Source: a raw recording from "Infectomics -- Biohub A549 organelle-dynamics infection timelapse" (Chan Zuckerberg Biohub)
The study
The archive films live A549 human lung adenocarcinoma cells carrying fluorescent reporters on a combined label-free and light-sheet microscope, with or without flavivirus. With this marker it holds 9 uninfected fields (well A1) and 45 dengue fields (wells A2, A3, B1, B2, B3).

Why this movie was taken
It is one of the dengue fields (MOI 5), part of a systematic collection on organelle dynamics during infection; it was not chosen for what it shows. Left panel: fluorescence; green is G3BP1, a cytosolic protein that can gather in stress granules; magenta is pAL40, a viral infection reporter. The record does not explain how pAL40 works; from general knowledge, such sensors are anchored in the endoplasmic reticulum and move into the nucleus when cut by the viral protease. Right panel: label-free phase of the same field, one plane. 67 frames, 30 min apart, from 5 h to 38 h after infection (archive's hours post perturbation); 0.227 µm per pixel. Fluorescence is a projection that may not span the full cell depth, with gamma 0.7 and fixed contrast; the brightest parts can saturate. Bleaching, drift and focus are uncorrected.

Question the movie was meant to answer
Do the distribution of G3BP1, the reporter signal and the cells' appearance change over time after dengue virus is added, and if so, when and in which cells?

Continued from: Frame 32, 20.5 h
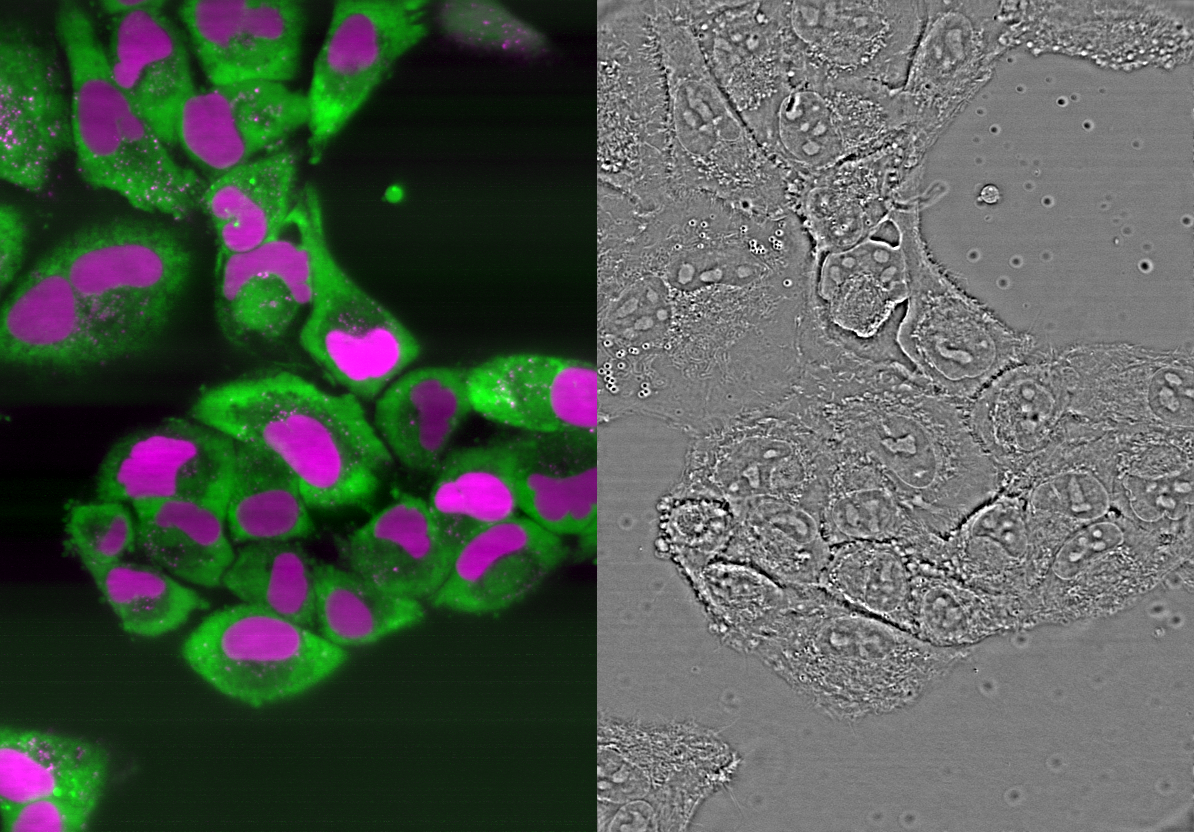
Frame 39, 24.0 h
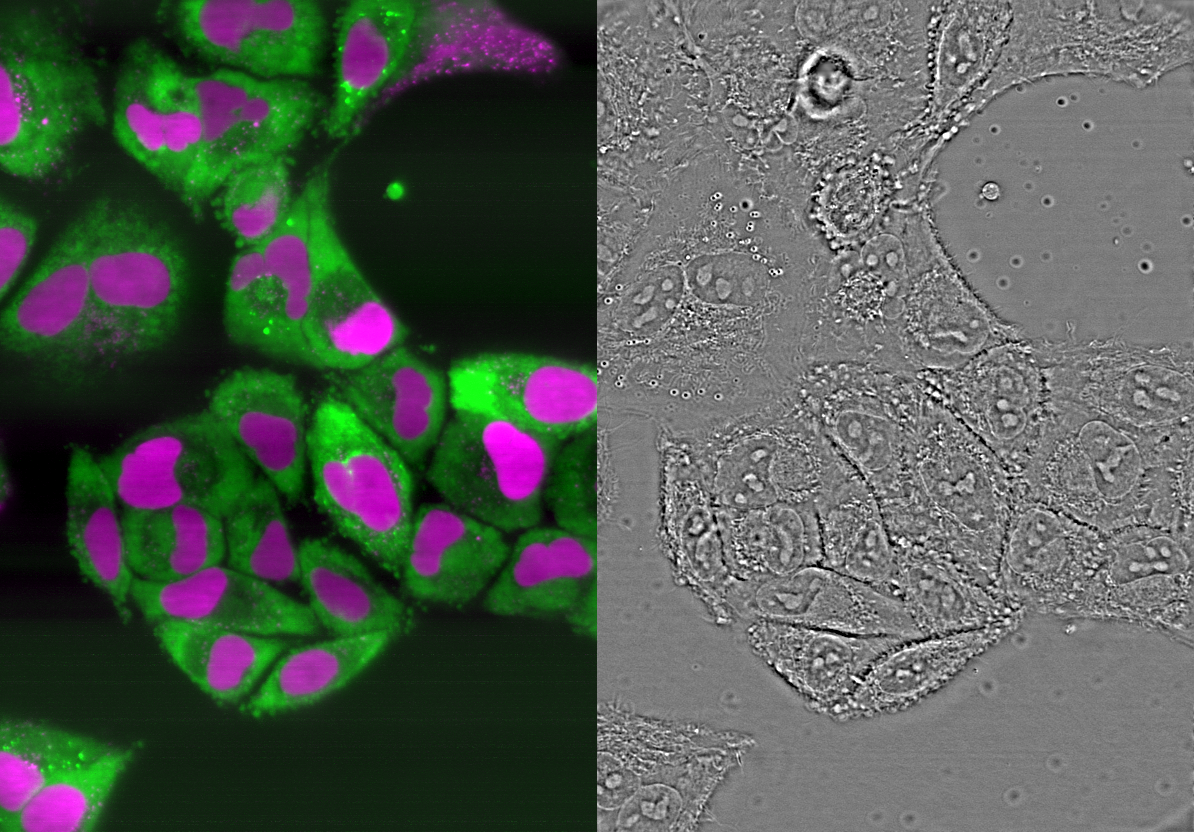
The first clear death in this field removes the strongly pAL40-positive cell just above the lobed-nucleus cell. Between 20.5 and 21.0 h it collapses into a blebbing mass in phase and its G3BP1 and nuclear reporter disappear; by 22.0 h a rounded, refractile corpse remains and two neighbours move into its space. The blebbing suggests apoptosis, possibly driven by infection, but the signal loss could mean membrane rupture or lifting out of the projected depth. Its few small G3BP1 bodies had cleared by 19.5 h, so it did not die with granules visible.

The lobed-nucleus cell below now contracts and rounds, with a beaded margin and dimmer G3BP1, so it may be failing too. Candidate stress granules also start abruptly at 21.5 h in the narrow cell at the top of the gap, whose G3BP1 was smooth at 21.0 h, and persist through 24.0 h. In the capped-nucleus cell small bodies reappear around the hollow from 22.0 h, and the lower-left corner cell forms bodies again from 23.5 h, so assembly can recur in one cell. The high-G3BP1 central cell retracts off a dim-nucleus neighbour; its marginal beads are probably blebs or retraction remnants.

Yet the lowest pAL40-positive cell reaches metaphase at 23.0 h, divides by 23.5 h and re-spreads, so fates diverge among reporter-positive cells.

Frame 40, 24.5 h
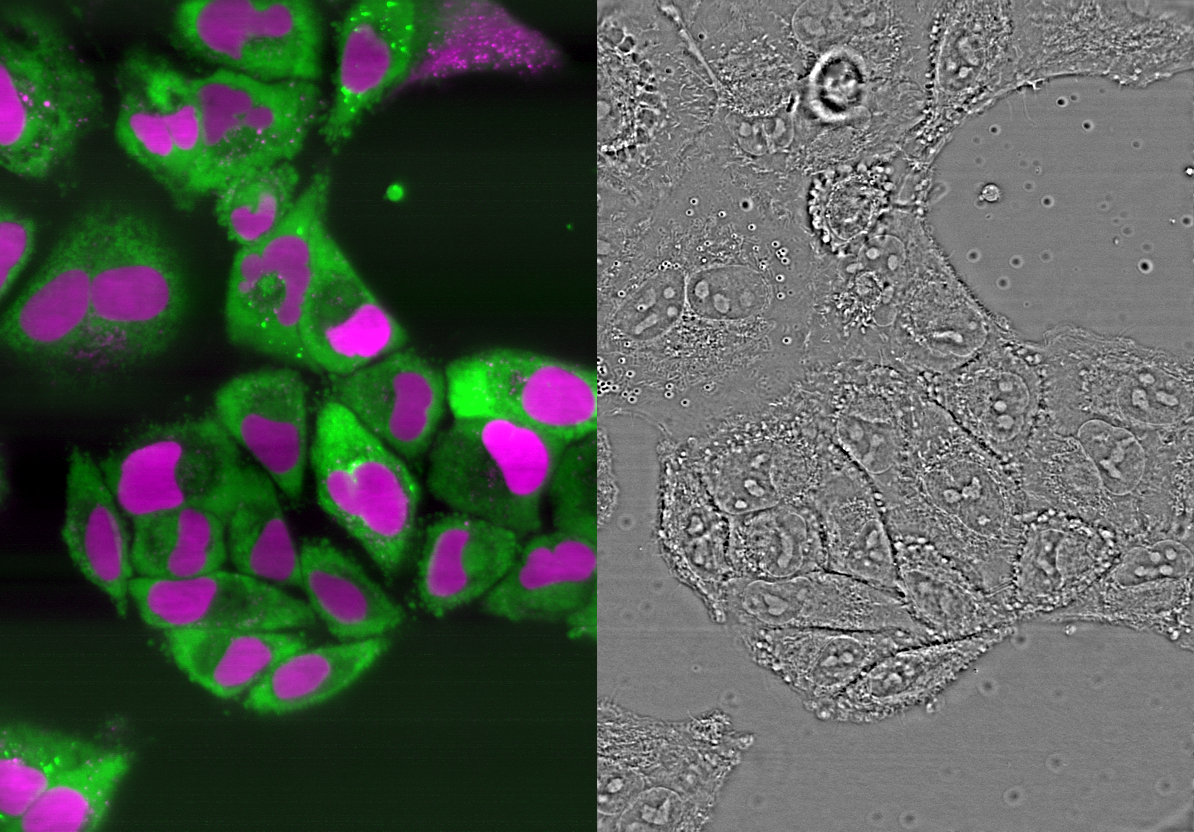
Contraction is spreading to more pAL40-positive cells without becoming death yet. The cell right of the island's lower edge draws in from its neighbours within this half hour and gains a beaded margin, while its nucleus curves into a crescent around a rounded patch of cytoplasm. Its nucleus and nucleoli remain, so this is not established mitosis; rising actomyosin tension or weakening adhesion is more likely, and infection stress is only one possible cause. A pAL40-positive cell at the upper-left edge begins to fill with small clear vacuoles beside its nucleus, barely evident at 24.0 h. The already rounded lobed-nucleus cell keeps nuclear pAL40, so it has not followed its neighbour's abrupt collapse.

The capped-nucleus cell retains a diffuse G3BP1 patch in its nuclear hollow, with small bodies outside it, so renewed granule assembly persists modestly. Similar nuclear indentations beside G3BP1-poor cytoplasm occur in several cells without dense G3BP1 bodies, so an organelle or membrane mass probably shapes these nuclei. It need not be viral: shallower notches beside pAL40 puncta were present at 5 h.

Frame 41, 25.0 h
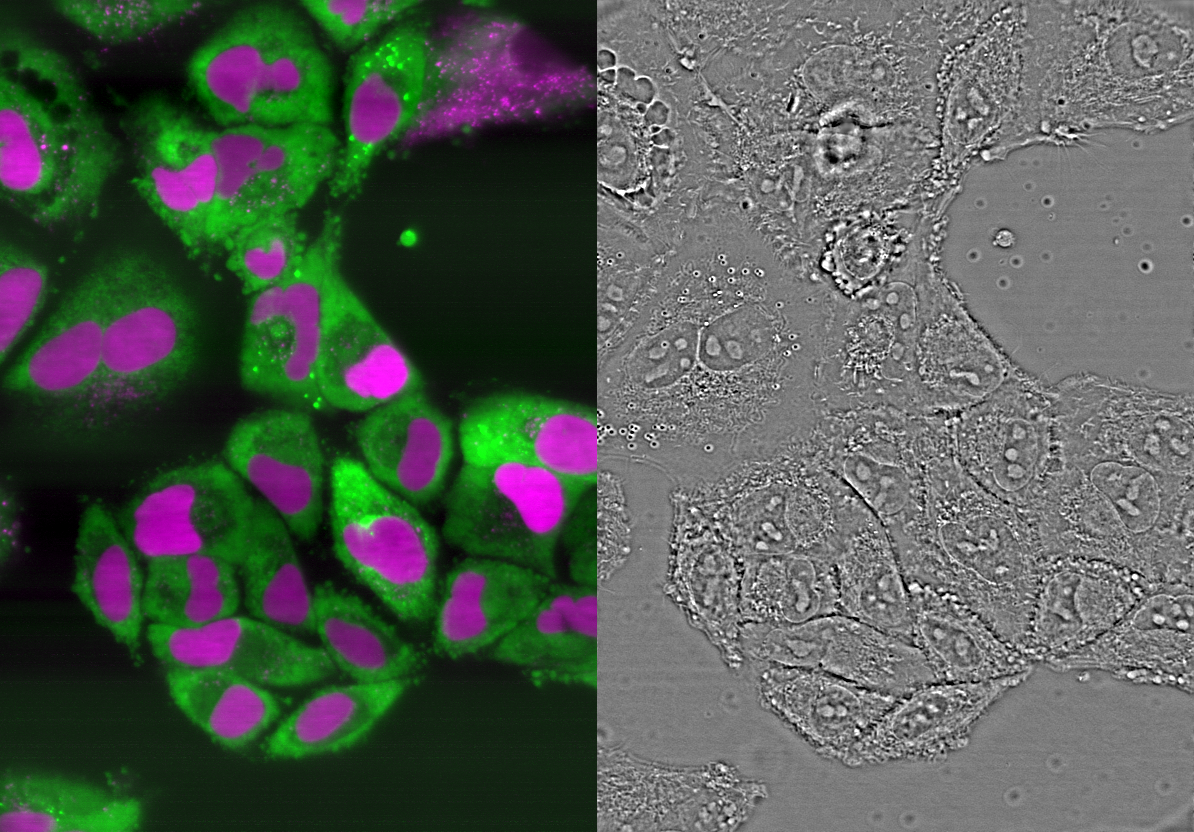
Contraction looks reversible in one cell but keeps progressing in another. The crescent-nucleus cell right of the island's lower edge, which had just drawn in, extends toward its neighbour again. That favours a fluctuation in tension or adhesion over commitment to death. The rounded lobed-nucleus cell instead shrinks further and its nucleus becomes more compact, though nuclear pAL40 persists, so its membrane barrier probably still holds.

G3BP1 bodies persist beside the nuclear hollow of the capped cell, and around the nucleus of the narrow cell beside the pAL40-speckled cell at the upper right, whose candidate stress-granule response has now lasted over three hours. The high-G3BP1 central cell fills its nuclear notch more broadly with G3BP1. In the upper-left edge cell the vacuoles, small half an hour ago, swell into a row of large clear compartments that exclude G3BP1 around the nucleus. Swelling this fast suggests endolysosomes or macropinosomes taking up fluid and fusing, though dilated ER is also possible.

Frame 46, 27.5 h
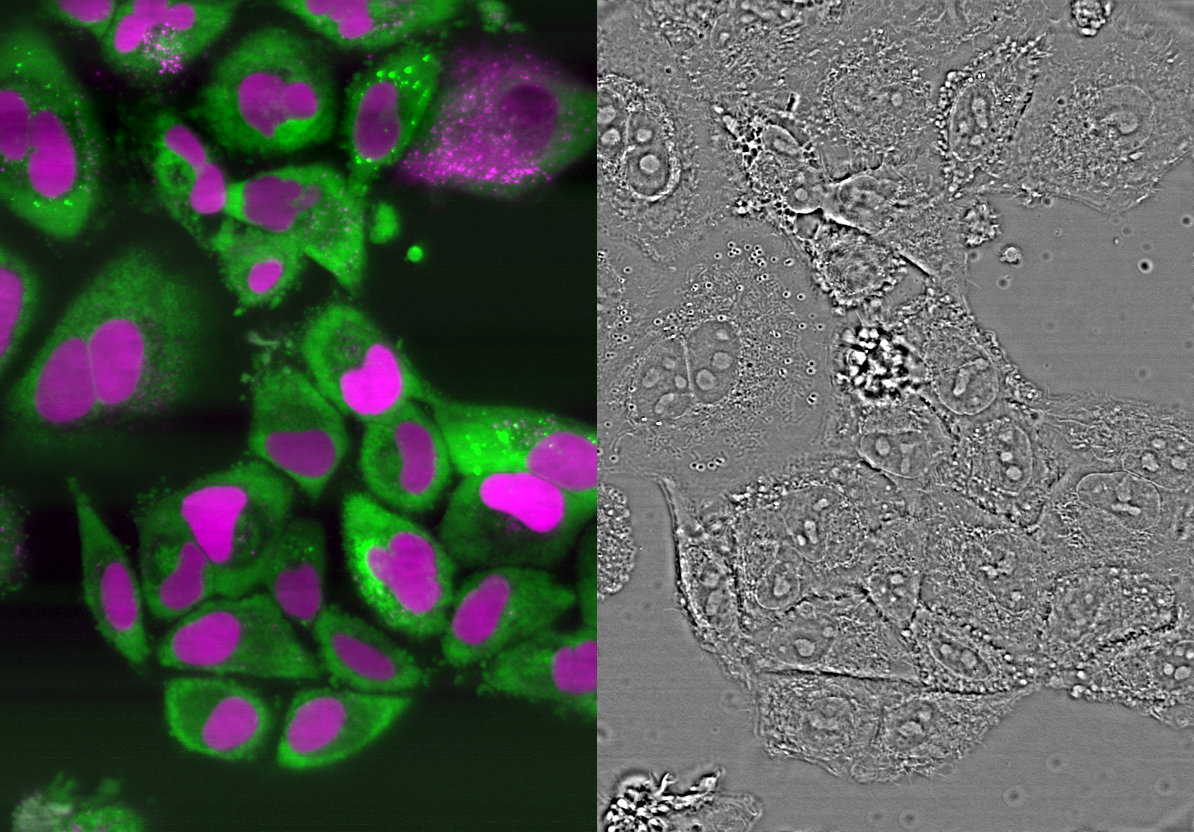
The capped-nucleus cell dies, having twice formed candidate stress granules. At 25.5 h it is still spread, with small G3BP1 bodies; by 26.0 h it has shrunk and is blebbing, and by 26.5 h G3BP1 and pAL40 are mixed in a bubbling, refractile mass. Its fluorescence then fades while the corpse remains in phase. This fits apoptosis followed by membrane leakage, with infection the probable but unproven driver. One cell at the lower-left edge, where G3BP1 bodies had come and gone twice, collapses similarly by 26.5 h. The 21 h death too followed a brief episode of bodies, so granules are clearly not reliably protective; whether they mark cells nearer death cannot be judged from three cases.

The rounded lobed-nucleus cell, which I thought was failing, instead re-spreads with an oval nucleus, although it had one of the longest granule episodes. Its upper-left neighbour narrows, with a constricted nucleus and beaded edge. The vacuoles in the upper-left edge cell clear by 26.0 h, so that swelling was reversible.

G3BP1 bodies sharpen by 27.0 h in the bright right-hand cell and persist at the upper right, so granule assembly, if that is what they are, remains cell-specific.

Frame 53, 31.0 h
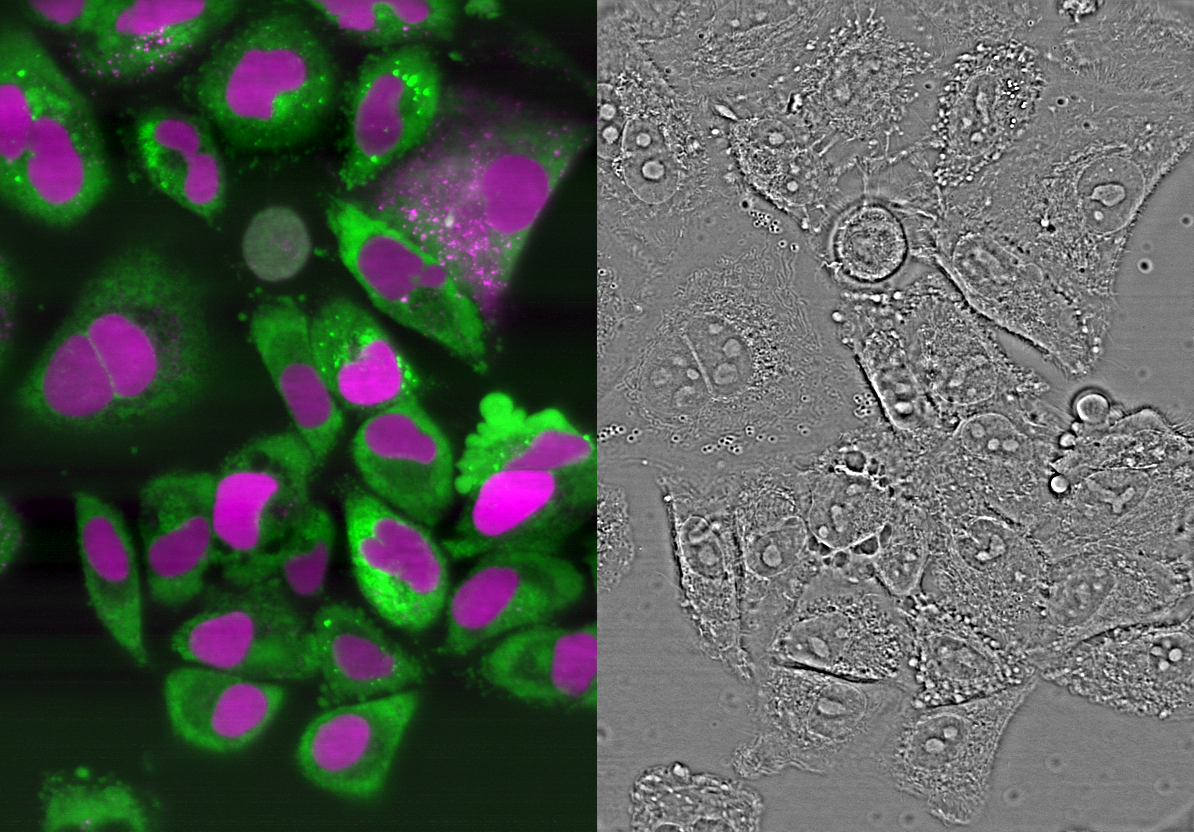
Some cells divide while others die. The small cell with a compact nucleus, in the upper cluster, loses its nuclear shape by 30.5 h; at 31.0 h it is a smooth sphere, tethered to the substrate, in which dim G3BP1 and pAL40 mix. That is how the earlier mitotic cells looked once their nuclear envelopes broke down, so it is probably entering division; a swelling, lysing cell is less likely. By contrast, the high-G3BP1 cell on the right contracts and throws out large G3BP1-filled blebs at 31.0 h while keeping pAL40 in its nucleus, probably early apoptosis. It carried G3BP1 bodies beforehand.

The bright-nucleus cell between them begins a new candidate granule response at 28.5 h, and its bodies persist around the nucleus.

Two pAL40-positive cells fill with G3BP1-excluding vacuoles from about 28.5 h, largely cleared by 31.0 h, so this swelling is again reversible.

The speckled upper-right cell's nucleus is darker than its cytoplasm until 29.5 h; its pAL40 then climbs about 2.5-fold by 31.0 h and overtakes the cytoplasm, probably late protease cleavage: infection appears asynchronous.

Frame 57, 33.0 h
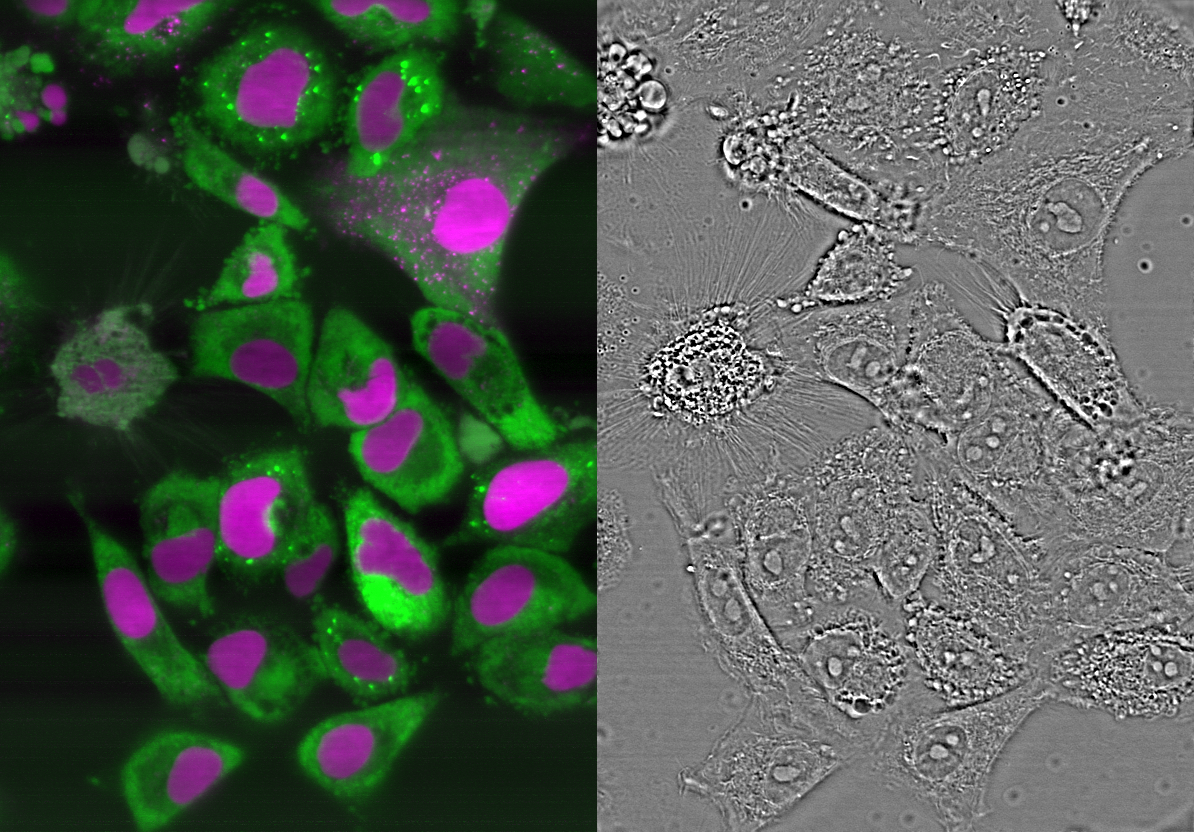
Reporter-positive cells can still divide. The smooth sphere of 31.0 h splits by 31.5 h, and by 32.0 h two small daughters have regained pAL40-containing nuclei, as expected when envelopes reform and re-import a soluble fragment.

Other cells do die. The blebbing high-G3BP1 cell loses its nuclear pAL40 and fades to a corpse by 32.0 h, and the bilobed-nucleus cell above the dividing pair collapses at the same time. At 33.0 h, the upper-left edge cell has broken into blebs with separate pAL40-rich pieces, probably apoptotic nuclear fragmentation. The large binucleate cell, flat until 32.0 h, retracts to a granular mass on long adhesion fibres; its two nuclei shrink and lose pAL40, suggesting cell failure rather than mitosis.

G3BP1 bodies multiply in the upper cell but largely disperse in the central bright-nucleus cell, whose nucleus becomes a crescent, so candidate granules remain dynamic. The speckled cell's nuclear pAL40 still rises, supporting late, continuing protease cleavage.

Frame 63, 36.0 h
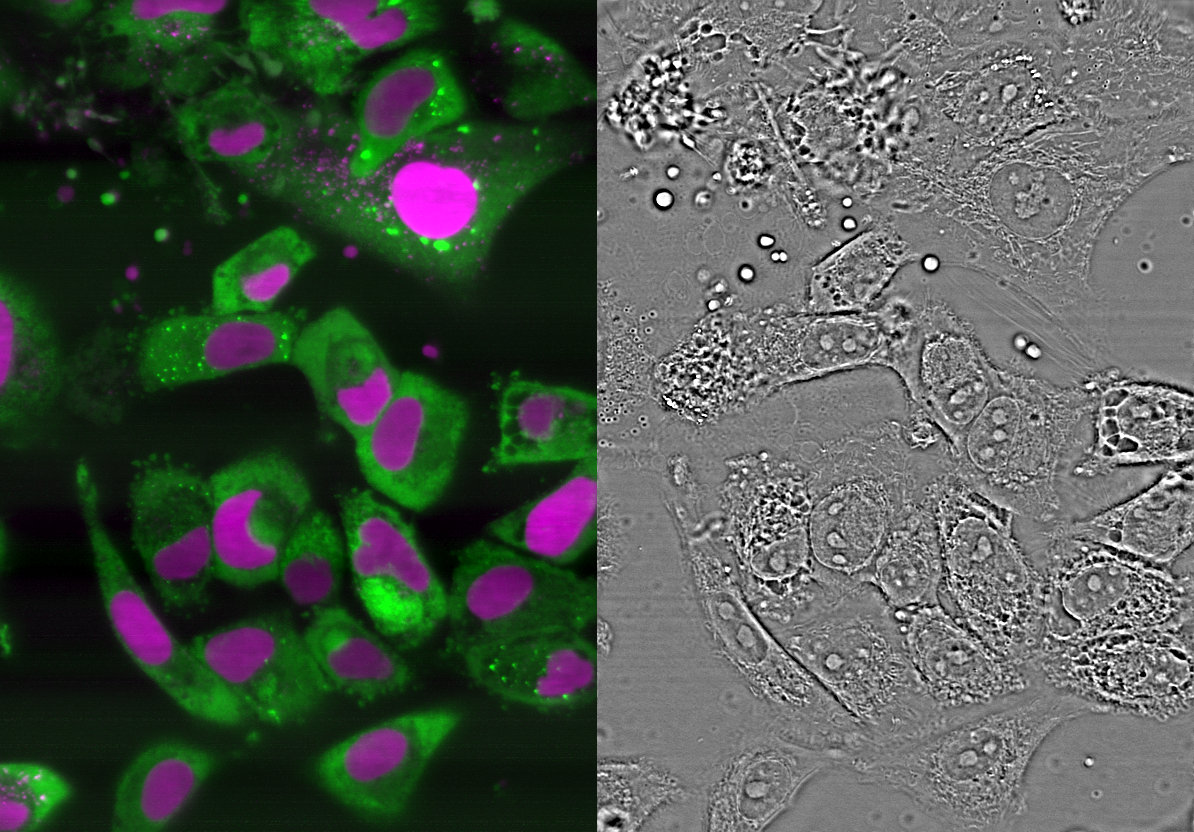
The late-responding speckled cell now shows an order of events: nuclear pAL40 overtook the cytoplasm by 31.0 h and is near its plateau by 34.0 h, and candidate stress granules follow only at about 34.5 h. Its cytoplasmic pAL40 haze thins as the nucleus fills, falling about fivefold between 29.5 and 35.0 h, as expected if cleaved fragments move into the nucleus. G3BP1 bodies then appear near the nucleus and become fewer and larger, consistent with condensate fusion. Translation arrest downstream of viral replication is a plausible cause. A paler-nucleus cell beside the former binucleate cell also forms bodies at 33.5 h and keeps them, whereas those around the bright crescent nucleus below disperse.

Granules again fail to guarantee survival. The granule-rich upper cell collapses by 33.5 h, its pAL40 splits into pieces, and fluorescence fades while floating vesicles accumulate, probably apoptotic bodies. The binucleate cell also loses its fluorescence by 33.5 h, confirming failure.

The small beaded cell rounds and blebs, yet re-spreads by 36.0 h. The right-hand elongated cell fills with G3BP1-excluding vacuoles that have not cleared.

